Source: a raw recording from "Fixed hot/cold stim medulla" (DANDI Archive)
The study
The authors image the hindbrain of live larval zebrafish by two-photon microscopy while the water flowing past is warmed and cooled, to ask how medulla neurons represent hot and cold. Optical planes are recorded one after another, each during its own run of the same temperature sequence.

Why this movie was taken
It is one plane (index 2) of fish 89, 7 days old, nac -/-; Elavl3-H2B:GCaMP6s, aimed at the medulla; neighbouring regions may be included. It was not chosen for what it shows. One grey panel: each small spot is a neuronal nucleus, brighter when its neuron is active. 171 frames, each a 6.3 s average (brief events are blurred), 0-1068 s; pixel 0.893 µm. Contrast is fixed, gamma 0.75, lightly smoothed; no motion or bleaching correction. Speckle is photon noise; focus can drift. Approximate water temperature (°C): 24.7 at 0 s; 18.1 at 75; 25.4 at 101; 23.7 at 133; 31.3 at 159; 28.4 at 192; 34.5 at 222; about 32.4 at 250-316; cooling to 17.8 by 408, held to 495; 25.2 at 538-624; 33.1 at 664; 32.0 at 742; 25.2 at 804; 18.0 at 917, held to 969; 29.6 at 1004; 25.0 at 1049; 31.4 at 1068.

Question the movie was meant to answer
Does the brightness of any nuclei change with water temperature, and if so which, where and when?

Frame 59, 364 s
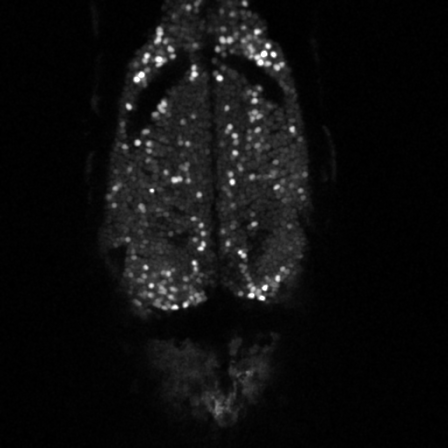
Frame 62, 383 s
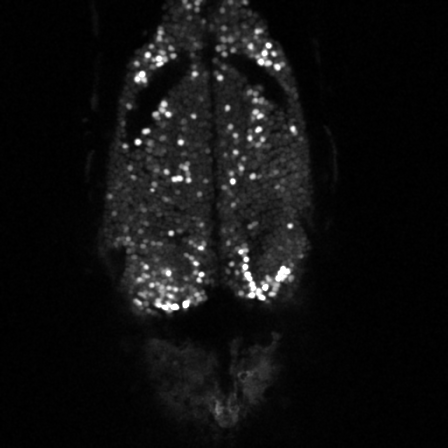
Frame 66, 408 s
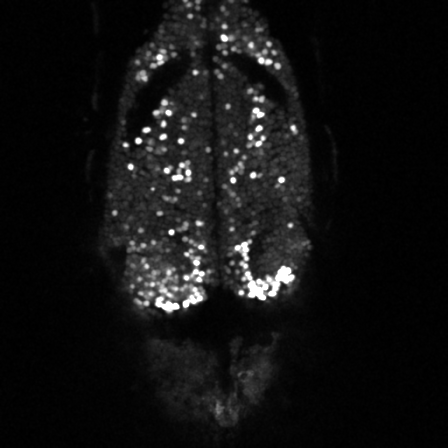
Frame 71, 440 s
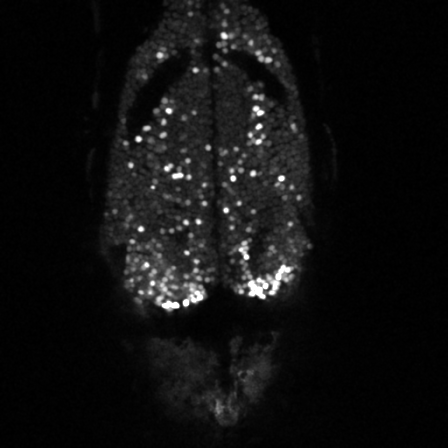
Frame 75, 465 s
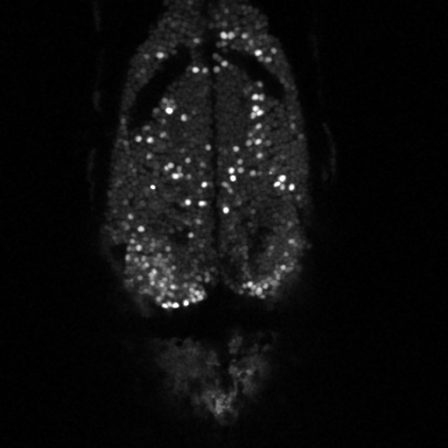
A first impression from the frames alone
A bilateral granule-like edge zone responds only to the long cooling from 32 °C. Seen: the chain and both rostral edges become intensely bright at 364-427 s. They stay near baseline at 57-75 s and 905-942 s, when the water is equally cold and the dense lateral group is bright instead. The opposite half's edge follows the same rule, so this looks like two zones, edge versus lateral, and not only a left-right switch as the summary suggested. Inference: the edge zone encodes the size of the drop, cooling from an adapted warm state, or a behavioural state reached only in that cooling; the lateral zone encodes cooling near 20 °C.

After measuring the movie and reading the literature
Hindbrain edge cells strongly prefer one large cooling
In two young zebrafish, cells along the front edge of the imaged hindbrain lit up strongly in the one long cooling from warm water (about 31-32 °C) and weakly or not at all in two smaller coolings that ended at similar cold temperatures; why they prefer it is untested.

What makes these cells fire is not tested here: each run has a single effective cooling, in a fixed order, and swimming was not recorded. What they do is clear.

The fish was cooled to about 18 °C three times: briefly from 24, at length from 32, and again from 25. Two strips of densely packed cells at the front edge of the imaged hindbrain lit up intensely in the second cooling. Of 76 nuclei in that zone 33 were selective for it, against 8 of 274 elsewhere. Taking every nucleus within 8 px of the front margin, 13 of 17 were selective. The preference is strong but not absolute: 10 of the 33 also passed the responder test in another cooling, and 48 of 76 nuclei in the zone respond in the first or third cooling, so the edge and lateral populations overlap.

It repeats. In a separate run of the same fish, evidently the same cells do it again (31 of 33 positions). A second fish, aged 5 days, has a matching bilateral cluster (17 of 23 nuclei). That is 2 of 2 fish at this level; three deeper planes do not test it.

The images are 6.3 s averages of one plane with fixed contrast and no motion correction. Averaging cannot create a response lasting over a minute. Saturation hides the peak in about a third of selective cells, which understates the preference; unsaturated cells show it too. The edge nuclei are in focus and dark in the third cooling.

Coldness alone and time in the cold fail: the second fish's cells start near 23 °C, before any time below 22.5 °C, while its other coolings reached 20 °C. Cooling rate is confounded in fish 89, where the long ramp was steepest; only fish 62 speaks against it, 0.093 against 0.091 °C/s. Within each run the fall over the last 60-90 s separates the effective cooling from the others, but across fish a common threshold survives only for a window near 90 s and a narrow 7.4-7.7 °C; 60 s and leaky-adaptation versions fail. A warm-history gate remains open. A brain-wide burst coincided with onset in fish 62 but not in fish 89. A cold-induced discharge is not excluded, though no travelling front was found. The cerebellar identity is inferred from layout and depth.

No source paper was found. The nearest paper opened describes cooling-responsive and nonlinear hindbrain cells over 22-30 °C; I saw no segregated large-drop rim there, but two relevant zebrafish papers could not be opened. Shuffled equal drops from different holds, with tail recording, would decide the cause.

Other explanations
1. Absolute cold: not sufficient. C3 reached 17.7 °C with little response; fish 62 responded from about 23 °C though its ineffective coolings reached 20.7 and 20.0.
2. Accumulated cold: not sufficient. At onset 0 s below 22.5 °C; c3 gave 106 s (fish 89) and 88.5 s (fish 62).
3. Cooling rate: about 15%. In fish 89 it is confounded, as the long ramp was the steepest (0.159 vs at most 0.124 °C/s in z2). Against it only fish 62: 0.093 effective, 0.091 ineffective, from approximate captions.
4. Warm-history gate (cooling soon after heat that also passes below about 25 °C): open, about 25%. C3 followed about 60 s near 25 °C; the 742-804 s cooling began warm but stopped at 25.2.
5. Swim or arousal state: about 10%. Bursts at 999 s (z2) and at 13-25 and 999 s (z0) did not light the zone and none accompanied its onset there; in fish 62 onset coincides with a burst at 402-408 s. Tail not recorded.
6. Spreading depolarisation or seizure-like event from cooling: about 10%. For: dense, intense, slow. Against: no significant front (nearest-neighbour onset p 0.70, 0.06, 0.97), recurrence, full recovery. 6.3 s frames would hide a fast front.
7. Focus shift: under 5%.
8. First exposure: unlikely, since it recurs in a separate run; fixed order within each run is untested.
(Percentages are rough and causes can combine.)

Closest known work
Nearest opened: PMC10310322 (passages read). Larval zebrafish, H2B:GCaMP6s, 22-30 °C random waves. Same: slow cooling-responsive classes (forebrain-enriched) and strongly nonlinear temperature neurons medial in rhombomeres 1-2. Differs: no drop as large as here; no rostral rim or large-drop preference in the passages read. Left as new: the spatially grouped rim with this preference.
PMC9946826 (passages read): mouse cortex, cooling from 32 °C; only a minority of cool cells recruited at larger amplitudes. Same: size-dependent recruitment. Differs: species, region, 2 s stimuli; no segregated zone described in the passages read.
PMC12151342 (passages read): zebrafish thermal behaviour and modelled mixed-selectivity neurons; no such zone in the passages read.
PMC11255392 (passages read): zebrafish granule cells with thresholds and varied time constants, for luminance.
PMC10624821 (abstract only): fly thermosensory ON responses independent of absolute temperature.
PMC5985529, PMC7299501: directly relevant zebrafish heat papers, not in the open collection, unread.

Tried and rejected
One threshold for both fish: fails at 60 s and for leaky adaptation, ties at 120 s, survives only near 90 s. Travelling wave: not supported. Fixed recruitment order across runs: rho 0.46, p 0.06, inconclusive. Deeper planes as a test: different anatomy. Ventral reading of the field: dropped because low z indices have higher display ceilings and z9/z11 show structures like ear and ganglia; not proven. Strict "only" wording: rejected by a check.

